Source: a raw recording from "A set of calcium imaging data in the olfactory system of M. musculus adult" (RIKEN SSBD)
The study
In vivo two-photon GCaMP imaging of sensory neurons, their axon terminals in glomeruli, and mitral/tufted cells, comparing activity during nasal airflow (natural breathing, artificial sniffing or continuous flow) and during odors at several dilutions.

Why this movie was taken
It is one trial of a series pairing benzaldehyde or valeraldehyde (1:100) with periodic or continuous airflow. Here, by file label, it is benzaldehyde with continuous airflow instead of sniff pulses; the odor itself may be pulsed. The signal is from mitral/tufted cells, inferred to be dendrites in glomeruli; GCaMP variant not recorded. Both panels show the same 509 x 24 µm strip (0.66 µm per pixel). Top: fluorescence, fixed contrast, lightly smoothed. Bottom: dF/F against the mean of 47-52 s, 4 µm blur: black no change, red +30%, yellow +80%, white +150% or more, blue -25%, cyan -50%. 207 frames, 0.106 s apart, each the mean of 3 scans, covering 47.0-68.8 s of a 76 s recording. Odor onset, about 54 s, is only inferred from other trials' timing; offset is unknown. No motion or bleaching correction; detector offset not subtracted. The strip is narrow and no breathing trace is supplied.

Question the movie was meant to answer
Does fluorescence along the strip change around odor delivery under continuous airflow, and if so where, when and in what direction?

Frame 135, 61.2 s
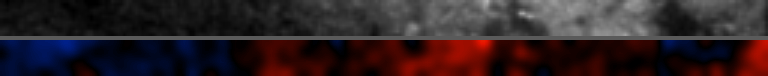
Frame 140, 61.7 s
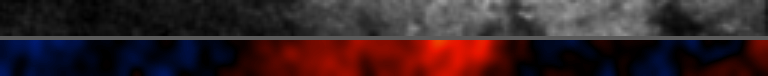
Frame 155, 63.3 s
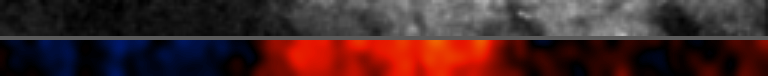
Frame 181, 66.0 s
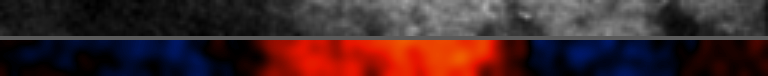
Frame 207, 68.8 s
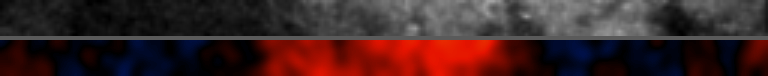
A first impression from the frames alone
After the last pulse, calcium falls, then climbs to a plateau higher than the final troughs during odor. Seen: the patch falls to about 8% above baseline at 61.3 s, then rises over about 2 s and stays near 20-30% to the end. That exceeds the last trough during the pulses, about 15%. Notes report the same pattern in a repeat benzaldehyde trial with continuous flow but not with periodic airflow or valeraldehyde. Inference: indicator decay cannot produce a rise, and odor simply washing out would not readily give a dip followed by recovery. Release from pulse-driven inhibition, recovery from adaptation with odor still present, or recurrent tuft excitation would fit. An alternative is slow focus drift, because bright puncta in the adjacent gap look somewhat different late in the movie.

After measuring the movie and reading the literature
Smell signal dips, then partly returns after pulses
In both of two trials, when a train of benzaldehyde pulses ended, the signal from one glomerulus-like patch in a mouse's olfactory bulb dropped almost to its starting level and then climbed back within about two seconds to a raised level that slowly faded, while its neighbours stayed near or below their starting level.

What could not be tested comes first: these files hold no odor trace, flow trace, sensory-axon signal or calcium-insensitive reference, so no cause can be established.

The event itself is real in 2 of 2 benzaldehyde trials under continuous airflow. A glomerulus-like patch follows ten pulses about 0.6 s apart. When they stop, its calcium falls to 8% above baseline, rises to 20% within about half a second and reaches 28% by 63-66 s; in the repeat it goes from 1% to 21% to 24%. The rise at 0.5-1.3 s after the minimum is 11 and 18%, against at most 3.5 and 2.2% for the same statistic in the pre-odor baseline, and the grey panel agrees. Gap, right and far-left regions change by 5% or less. Averaging three scans and blurring cannot create such a local rise. Zero lateral shift and an activity-like texture speak against focus drift, although the patch texture changes slightly more than in the valeraldehyde/continuous trials.

The first reader's description needs two corrections. The late level exceeds the last trough (15% and 8%), but not the mean level during the final pulses (42% and 33%). And it fades after 64 s in both trials, by 1.0 and 2.8 %/s.

It is absent in this patch in 4 of 4 other trials. After valeraldehyde the patch sinks to about -15% and creeps back. The benzaldehyde/periodic trial says little, because its response had collapsed before the train ended.

My favoured reading, at about even odds, is a lingering benzaldehyde-driven excitation of a sensitive glomerulus, briefly hidden by suppression after the last pulse. Suppression is visible on its own elsewhere, but measurements also went against me: it recovers slowly in this patch with valeraldehyde and far left with benzaldehyde, and quickly only far left with valeraldehyde; and adding an undershoot template improved fits little. Release from inhibition with self-sustained bulb activity, or sensory neurons recovering from saturation, therefore remain live.

The source paper was not available, so Fig 8/S8 is unchecked. The nearest paper opened, PMC13066794, describes inverted OFF activity in mouse mitral/tufted glomeruli and proposes release from inhibition; PMC8059884 describes glutamate input outlasting some odors. What is left as new is small: a driven glomerulus that dips, then returns to a positive level, in two trials of apparently one field. The decisive test is sensory-axon imaging in the same glomerulus, with nasal odor measured and the nose flushed after the last pulse.

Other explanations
1. Active off-rebound or persistent mitral/tufted firing released from inhibition, without continuing sensory input: about 20%. For: fast rise not matched by undershoot recovery elsewhere in benzaldehyde trials. Against: the level fades and never exceeds mean pulse drive; no input recording. 2. Sensory neurons recovering from saturation or adaptation as odor clears: about 18%. For: response in this patch fell from at least 145% (display-capped) to about 59%, and collapsed under periodic flow. Against: the collapsed trial shows no later recovery. 3. Extra odor wave or valve/flow change at train end: about 7%. Against: other glomeruli and valeraldehyde trials do not show it; not excluded without a photoionization trace. 4. Focus drift or motion: about 4%. Against: sharp confinement, zero shift, flat neighbours, 2 of 2 repeat. For: slightly larger texture change than in valeraldehyde/continuous trials, no reference channel. 5. Indicator decay alone: about 1%, cannot give a rise.

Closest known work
Nearest opened: PMC13066794 (passages read): mesoscale imaging of mouse mitral/tufted dendrites in glomeruli after 5 s odors; OFF activity anticorrelated with ON activity, rebound excitation of glomeruli suppressed by odor, release from local inhibition proposed. Same: cell type, post-odor dynamics, suppression of formerly active glomeruli (as with valeraldehyde here). Left as new: the strongly driven glomerulus itself dips and then returns to a positive level; not in the passages read, the whole paper was not read. PMC8059884 (passages): glutamate input to mitral/tufted dendrites includes 'prolonged increases that returned slowly to baseline after odorant offset'; supports lingering input, no dip and recovery in passages read. PMC3578271 (passages): juxtaglomerular neurons with transient OFF responses; different cells. PMC6397952 (passages): mitral/tufted cells signalling concentration decrements; different measure. PMC8127944 (passages): plume tracking, offset excluded from the analysis. PMC8474650 (opened, no matching words). Patterson 2013, odor afterimage (PMC3761593), not available. Matsumoto 2009, odor-induced persistent discharge of mouse mitral cells, seen only as a reference in a check, not opened.

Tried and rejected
Focus drift as main cause: zero shift, flat neighbours, activity-like texture. Chance dip and rise: exceeds the baseline null 3-fold and 8-fold. Leftover pulses: no ripple. Pure monotonic decay: cannot give the rise. Simple sum of slow decay and undershoot template: only a partial fit. Three-exponential fit: unstable in 153, not used. Suppression recovering fast everywhere: came out negative in most patches. Benzaldehyde/periodic as evidence for an airflow effect: rejected, since that response had collapsed by about 58 s and it is one trial with a later file number.

